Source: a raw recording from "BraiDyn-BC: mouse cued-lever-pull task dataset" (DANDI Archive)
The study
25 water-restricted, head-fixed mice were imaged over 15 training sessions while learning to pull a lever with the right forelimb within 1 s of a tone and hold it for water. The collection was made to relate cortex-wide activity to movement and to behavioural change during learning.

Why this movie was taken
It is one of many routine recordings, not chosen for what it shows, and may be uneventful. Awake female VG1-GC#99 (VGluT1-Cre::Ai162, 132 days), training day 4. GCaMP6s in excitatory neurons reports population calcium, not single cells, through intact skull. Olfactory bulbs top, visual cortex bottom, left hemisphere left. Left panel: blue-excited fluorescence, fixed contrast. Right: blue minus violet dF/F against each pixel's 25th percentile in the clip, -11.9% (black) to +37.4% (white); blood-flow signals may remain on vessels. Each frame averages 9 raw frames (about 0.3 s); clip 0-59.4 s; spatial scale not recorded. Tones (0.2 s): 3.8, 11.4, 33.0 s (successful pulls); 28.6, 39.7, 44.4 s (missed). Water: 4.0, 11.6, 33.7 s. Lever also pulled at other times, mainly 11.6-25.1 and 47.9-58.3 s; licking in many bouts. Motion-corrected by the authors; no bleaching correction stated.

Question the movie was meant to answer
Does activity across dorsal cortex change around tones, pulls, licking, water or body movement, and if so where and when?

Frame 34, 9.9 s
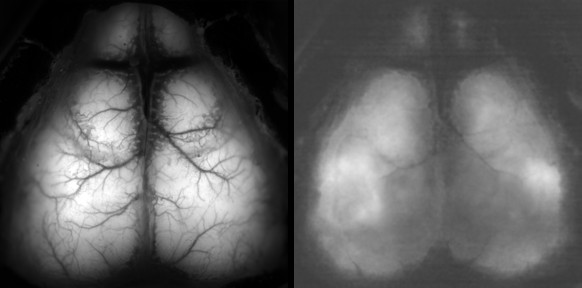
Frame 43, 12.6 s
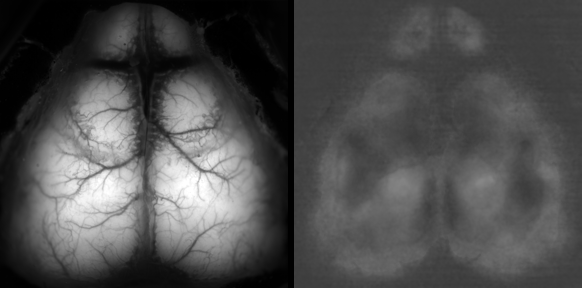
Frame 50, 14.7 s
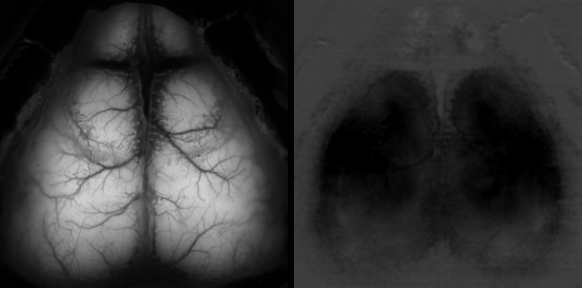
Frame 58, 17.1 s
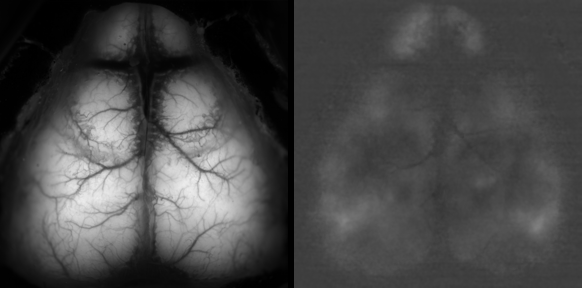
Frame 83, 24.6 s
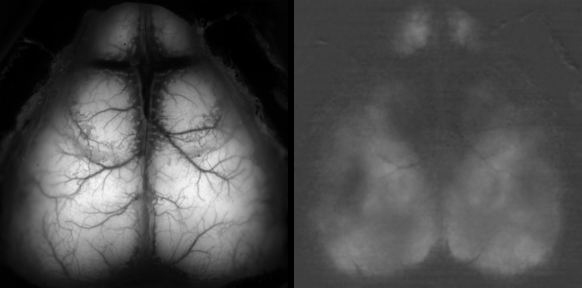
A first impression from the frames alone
Medial frontal and medial parietal cortex act as opposite ends of a push-pull axis. Seen: with parietal patches bright, paired medial frontal spots are low (6.6, 8.4, 24.6, 45.6, 54.3, 55.8 s). With parietal patches at their darkest, medial frontal cortex is at or above baseline (3.3, 42.3, 52.5, 59.4 s). The 6.6 and 52.5 s maps look like near mirror images in the same places. The notes describe medial frontal sparing and parietal lag separately, but not as one reciprocal pattern. A global arousal or movement signal should move both areas the same way. Inference: movement execution, with body feedback, may alternate with a pause or re-initiation state in medial frontal cortex. Known: cortical areas can be negatively correlated once the global mean is removed, but here the opposition shows without such removal.

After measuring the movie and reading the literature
Front and body areas mostly move together
A frontal and a parietal patch of mouse cortex that looked like opposites mostly brighten and dim together in all six movies checked; the frontal patch usually peaks earlier around the start of licking, so the two look opposed only at certain moments or after shared activity is subtracted.

What came out against the finding goes first. The first reader proposed that a medial frontal and a medial parietal patch are opposite ends of a push-pull axis, visible without removing any shared signal. Raw correlation is positive in six of six movies from four mice (+0.34 to +0.66), wherever the regions are placed. Causal tests, true violet traces and whisker video could not be run.

The striking frames are real. At 6.6 s the parietal patch is at +18% and the frontal patch at -1.6%; at 42.3, 52.5 and 59.4 s the parietal patch is near -10 to -12% and the frontal patch slightly positive. But only six of the ten named frames have opposite signs, and over the movie 21 of 199 frames show opposite deflections against 131 with the same sign. Reading stills against a per-pixel baseline, with the parietal patch clipped at black, favours the impression.

After the cortex-wide mean is regressed out, the two are negatively related in six of six movies (-0.38 to -0.67 with a mean excluding both areas). The strictest version beats chance in five of six; it fails in the mouse that did not lick. The pair is not unique: other pairs are as negative, and mean removal itself makes some negative correlation. The estimated violet signal carries a weaker version in four movies and a stronger one in one, so blood flow is not fully excluded.

The best reading is a difference in time course on shared activity. The parietal patch follows the frontal one by 0.3-0.6 s in five of six movies. The frontal patch peaks first at 40 of 52 lick onsets, against about 28 expected from shifted times. In the main movie alone it is 6 of 10, which chance could give, and at three onsets there the parietal rise came first. The parietal patch tracks body load in six of six (r 0.61-0.83). Lagged shared activity weakens the opposition in six of six but leaves much of it in two. The frontal patch co-varies with barrel cortex after mean removal, which hints at whisker/frontal versus limb/trunk groups, but controlling for barrel cortex does not remove the opposition. That grouping, and any cause, is untested.

The pause idea fails: frontal activity is lower outside licking than during it in five of five licking movies.

The nearest paper is the source itself, which says that secondary motor cortex recovers quickly after a lever pull while primary motor and somatosensory areas stay raised. Behaviour-dependent frontal and hindpaw activity is also published. What is left as new is only the numbers for this pair in six one-minute clips. I found no paper reporting this pair as antagonistic in what I read, and the data do not require antagonism.

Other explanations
1. Genuine push-pull between MF and PAR. For: negative partial in 6 of 6, across hemispheres too (ML-PR -0.41, MR-PL -0.53 in main); residue after lagged means. Against: raw r positive in 6 of 6; negative 6 s windows are 0-11%; other pairs as negative. Causal test (inactivation) cannot be run here. About 8%.

2. Arithmetic of removing the mean. For: regression pushes some pairs negative by construction; PAR loads heavily on the mean (r=0.90). Against: median partial of typical pairs is -0.09 to +0.03, with MF-PAR in the lowest 0.5-9%. A contributor; about 12% as main cause.

3. Blood flow or violet subtraction. Estimated violet (blue minus corrected) partial r: -0.20, -0.41, -0.37, +0.04, -0.51, -0.29; blue alone -0.48, -0.59, -0.52, -0.60, -0.26, -0.65. A weaker violet version exists in 4 of 6, a stronger one in rec_16130661, none in rec_16130858. This partly meets the first reader's own refutation criterion. The estimate is indirect, with up to 9% blue clipping; true violet was not available. About 7%.

4. Medial frontal cortex as a pause state. For: MF at or above baseline in some lick gaps. Against: mean MF is lower outside licking than during it in 5 of 5 licking movies (1.1 vs 5.0, 1.6 vs 6.4, 3.1 vs 8.9, 1.3 vs 6.2, 4.0 vs 8.8), and its mean-removed signal barely tracks licking (r=-0.07 in main, -0.22 to 0.12 in others). About 3%.

5. Drift or repeated frames: smallest mean frame-to-frame change 1.8 grey levels; both halves agree.

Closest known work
NEAREST: PMC12307678 (opened), same dataset. Same: MOs recovers fast while somatosensory areas stay up after a pull. Differs: no pairwise correlation; sustained areas named are upper limb and nose, not hindlimb/trunk; aligned to pulls, not licks. Left as new: only the numbers for this pair (positive raw, negative partial, short lag).

PMC10592480, Shahsavarani 2023 (passages opened). Same: hindpaw cortex active in locomotion, frontal activity strong at rest and lower in locomotion; correlations depend on behavioural state. Differs: anterior LATERAL frontal cortex, running; its strong negative correlation is between rest-state coefficients, not areas.

PMC8285666, Esmaeili 2021 (passages opened). Same: spread from whisker areas to motor and then PPC and limb/trunk areas; area-specific suppression. Differs: orofacial suppression, trial-averaged, whisker cue.

PMC9671502 (passages opened): self-initiated lever pull, wide-field. Same kind of task and areas. Differs: pre-movement decrease and decoding; no MF-parietal push-pull in the passages read.

PMC13738511 / PMC13746218 (only abstract available): rotational mode in mouse cortex-wide calcium imaging whose phase predicts lever pulling. Same in kind: phase-shifted activity. Areas and dataset not given in the abstract.

PMC4923135 (abstract in search only): global signal regression in human fMRI may introduce spurious negative correlations.

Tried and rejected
- Raw push-pull: rejected, raw r +0.34 to +0.66 in 6 of 6.
- Slow shared drift hiding fast opposition: high-pass raw r still +0.33 to +0.76.
- Chance from autocorrelation: rejected in 5 of 6; rec_16130661 marginal.
- ROI placement: 60 random shifts keep both signs in 6 of 6; rec_16130661 weakens to -0.16.
- ROI leakage into the mean: sign kept in 6 of 6 when surrounds are excluded.
- MF-first order at lick onset as chance: rejected pooled (40 of 52, null limit 34), not in the main movie alone (6 of 10, limit 7.5).
- Barrel cortex as full explanation: rejected in 5 of 6.
- Tone-locked MF response: inconsistent; too few tones in three movies.
- Body load tracking the mean-removed balance (MF minus PAR): r -0.22 to -0.67, coarse 2 s bins only.

COULD THE DISPLAY OR PROCESSING HAVE MADE IT? Impression of push-pull: partly yes. The 25th-percentile baseline sets where zero lies for each pixel, so 'below' and 'above' are relative; a one-minute excerpt was read as chosen stills; PAR clips at black. The positive raw r does not depend on the baseline zero. Violet subtraction: see rival 3. Averaging to 0.3 s limits lags of 1-2 frames. Spatial mean removal creates some negative correlation.

NOT DONE: inactivation, full sessions, true violet trace, atlas registration, video regressors.

